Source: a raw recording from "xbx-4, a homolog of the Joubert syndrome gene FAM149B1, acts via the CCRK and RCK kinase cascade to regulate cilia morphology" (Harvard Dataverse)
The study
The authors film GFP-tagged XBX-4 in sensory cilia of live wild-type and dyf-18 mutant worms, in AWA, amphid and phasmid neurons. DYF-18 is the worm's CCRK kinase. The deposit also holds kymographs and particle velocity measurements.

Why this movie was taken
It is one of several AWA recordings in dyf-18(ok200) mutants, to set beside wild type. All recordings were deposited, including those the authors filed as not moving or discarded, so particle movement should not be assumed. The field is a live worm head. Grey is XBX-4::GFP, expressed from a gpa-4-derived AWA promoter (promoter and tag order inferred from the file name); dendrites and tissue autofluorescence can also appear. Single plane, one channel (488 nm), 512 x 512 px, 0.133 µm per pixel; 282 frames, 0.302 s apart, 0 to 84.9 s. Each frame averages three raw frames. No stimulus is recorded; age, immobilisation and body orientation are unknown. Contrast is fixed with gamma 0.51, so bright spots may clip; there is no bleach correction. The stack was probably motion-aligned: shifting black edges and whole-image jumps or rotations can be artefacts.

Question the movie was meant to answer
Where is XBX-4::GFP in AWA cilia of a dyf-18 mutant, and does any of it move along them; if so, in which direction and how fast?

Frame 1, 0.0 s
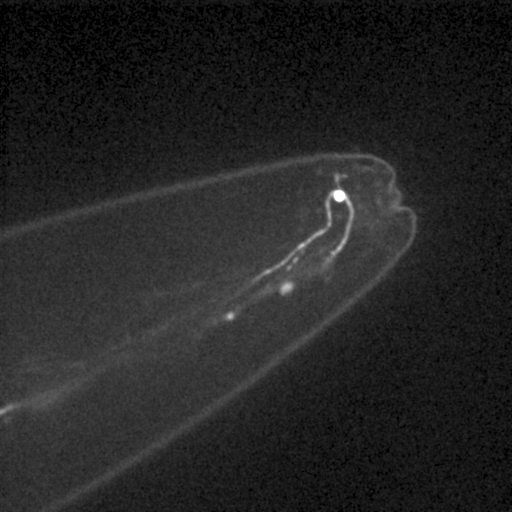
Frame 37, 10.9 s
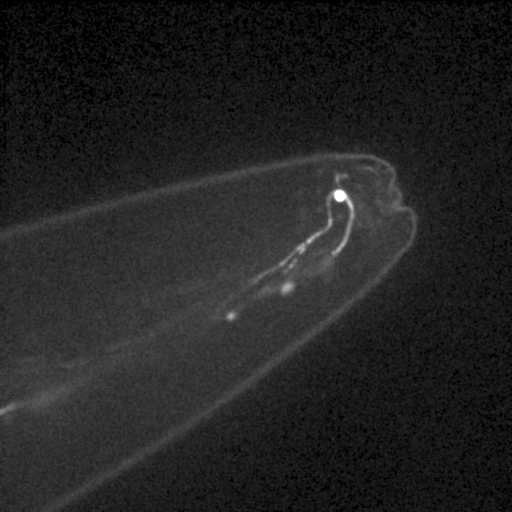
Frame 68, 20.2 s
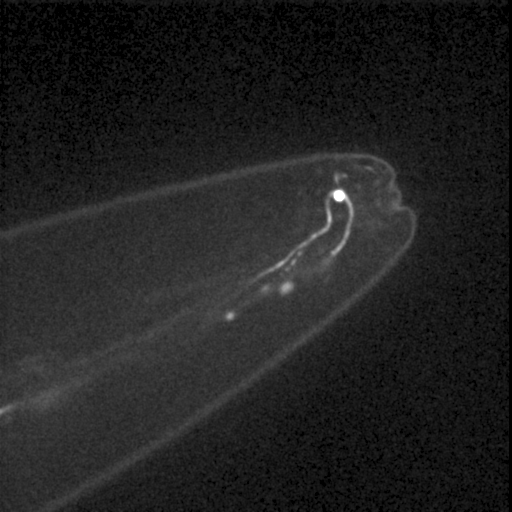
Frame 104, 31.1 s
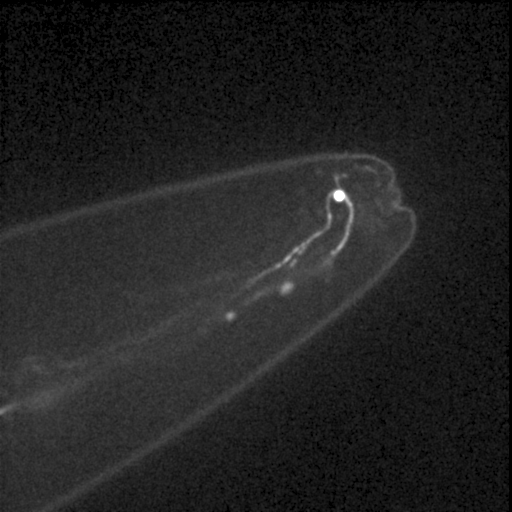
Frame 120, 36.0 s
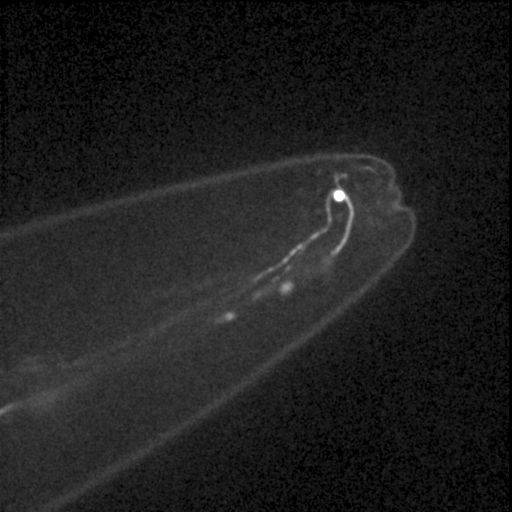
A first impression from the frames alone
A very large XBX-4 pool sits in the middle of the transport path, at a three-way junction, instead of at an obvious base or tip. The frames show the brightest XBX-4::GFP body where trains arrive along the shorter process (about 0.7 µm/s) and leave along the longer one. The body stays in place for 85 s. From other work, ciliary proteins commonly build up at the base or, when return transport fails, at the tip. A mid-path pool is different. By inference, the membrane or axoneme may be widened at a sharp bend or failed branch point, where XBX-4 can leave trains and rejoin them. The alternative is that the body is the ciliary base and the shorter process carries return traffic. The slow speed there argues against this but does not exclude it.

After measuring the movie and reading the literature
Cilium trains appear to cross a bright blob
In one mutant worm's smell-sensing cilium, a very bright stationary blob of the protein XBX-4 lies partway along the transport route, and at least in the first half of the movie the pattern of moving XBX-4 trains carries on past it with little delay.

First, what is missing. No base marker, bleaching or second plane exists, so base identity, exchange and depth cannot be tested. Continuity across the body, the main new measurement, came out in one of three bodies or spots tested, and fails in the second half of this movie.

The body is real: compact, stationary for 85 s, at least 12 times the typical process signal, and clipped, so its true brightness is extrapolated. Both arms and a dim stub run into it. A similar round body occurs in 1 of 3 other dyf-18 movies, 004; 012 has a smaller spot and 005 a junction without one. Neither of two wild-type movies has one, though wt_060 has a clipped patch at its hub. Mutant specificity is not established.

It lies mid-path. Trains approach on the shorter arm at 0.63-0.72 um/s and leave on the longer arm at 0.71-0.83, speeding up to 1.0-1.3 um/s. A few fast particles run the other way. That the shorter arm is proximal is inferred from these speeds.

Do trains keep their pattern across it? Over the whole movie 27 of 40 overlapping point pairs exceed a phase-randomised null, all 27 at the expected lag; in the first half 28 of 40, in the second 1 of 40. At 5 um separation, 6 of 6 pairs across the body pass, as do 7 of 7 in the shorter arm and 7 of 8 in the longer. In the second half the longer arm fails too (0 of 8), so power is low, but the shorter arm passes 5 of 7, so interrupted passage then is not excluded. The extra delay, about 0.9 s, could be a tracing error. Three-frame averaging and alignment cannot create such lags; projection could place the body beside the path.

A pool that fully mixes trains for 5 s would damp fluctuations to about a quarter; instead they grow after the body, which is unexplained. Residence up to about 3 s fits as well as none. Partial leave-and-rejoin therefore stays open; full mixing is unlikely.

The cause is untested: bulge, swollen blind branch tip or inert aggregate. In 004 and 012 continuity was not shown, with weak controls.

The paper could not be opened; the record shows XBX-4 movement was measured. The nearest opened result is mid-cilium IFT-B accumulation in other worm mutants; CCRK loss gives tip bulges in human cells. Left as new: one mid-path XBX-4 body that trains appear to cross, chiefly in the first half of one movie.

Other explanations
1. Body is the ciliary base and the shorter arm carries return traffic (about 8%). Against: both arms carry the same slow class in the same sense, and first-half continuity. For: no base marker.
2. Full leave-mix-rejoin in the pool as the main route (the reader's idea; about 15%). Against: in simulation a pool with 5 s residence would cut relative fluctuations to about 0.27 of the input, yet they are larger after the body (0.14-0.20) than before (0.09-0.11). The rise is itself unexplained (background, bunching or gating). For: residence up to about 3 s fits as well as none (r 0.46-0.50), and correlation alone separates longer times poorly because it falls similarly inside the arms. Partial exchange remains open; bleaching one arm is the missing test.
3. Swollen tip of a short blind branch overlapping the path in one plane (about 30%; compatible with the main explanation). For: the stub; tip bulges after CCRK loss. Against: the stub extends beyond the body and is dim.
4. Inert overexpression aggregate or vesicle beside the axoneme (about 25%; compatible). For: immobile, variable between animals. Against: at a split in 2 of 4 dyf-18 movies.
5. Imaging or processing artefact (under 3% for the body). Clipping inflates its apparent size. Three-frame averaging (0.3 s), smoothing and alignment cannot make a 6-12 s distance-dependent lag; common flicker would peak at zero lag. Projection could place a body beside the path onto it.

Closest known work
Nearest opened: PMC10200814 (passages): C. elegans wdr-31;elmd-1 mutants accumulate IFT-B proteins at cilia tips and/or the middle. Same: mid-cilium accumulation. Differs: genes, cargo, cells; no train continuity in the passages seen.
PMC8500422 (passages): CCRK-knockout human cells accumulate IFT proteins at bulged tips. Same: CCRK loss, bulged accumulation. Differs: tip, unbranched.
PMC9391949 (opened): DYF-18/DYF-5 shape AWA cilia; explains abnormal shape, no XBX-4 localisation.
PMC11593760 (passages), PMC6624019 (passages): AWA shape and base-compartment branches. PMC13126320 (passages): xbx-4 behaviour. PMC11217292 (abstract opening only): OSM-3CA and DYF-5.
The primary CCRK/MAK worm paper (Maurya 2019) was not found in the open collection.
Left as new: a mid-path XBX-4 body in AWA with train continuity across it, in one movie.

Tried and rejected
Against or uninformative: continuity in the second half (1 of 40) and middle half (0, with controls also 0); points 5 um before the body; detrending sensitivity (14 of 40 with the slowest filter); 004 (1 of 12, at zero lag) and 012 (3 of 9) (earlier test also negative). In 004, trains approach at 0.9-1.6 um/s and leave at 1.7-2.0 um/s, so both sides may not be one route. Exchange from bleaching: clipped and shifted. Fast return traffic on the shorter arm: not resolved, power ratio near 1. Stub kymographs too short. The automatic peak list repeated pixels of one body, so used for ratios only. No kymograph was made for wild type.

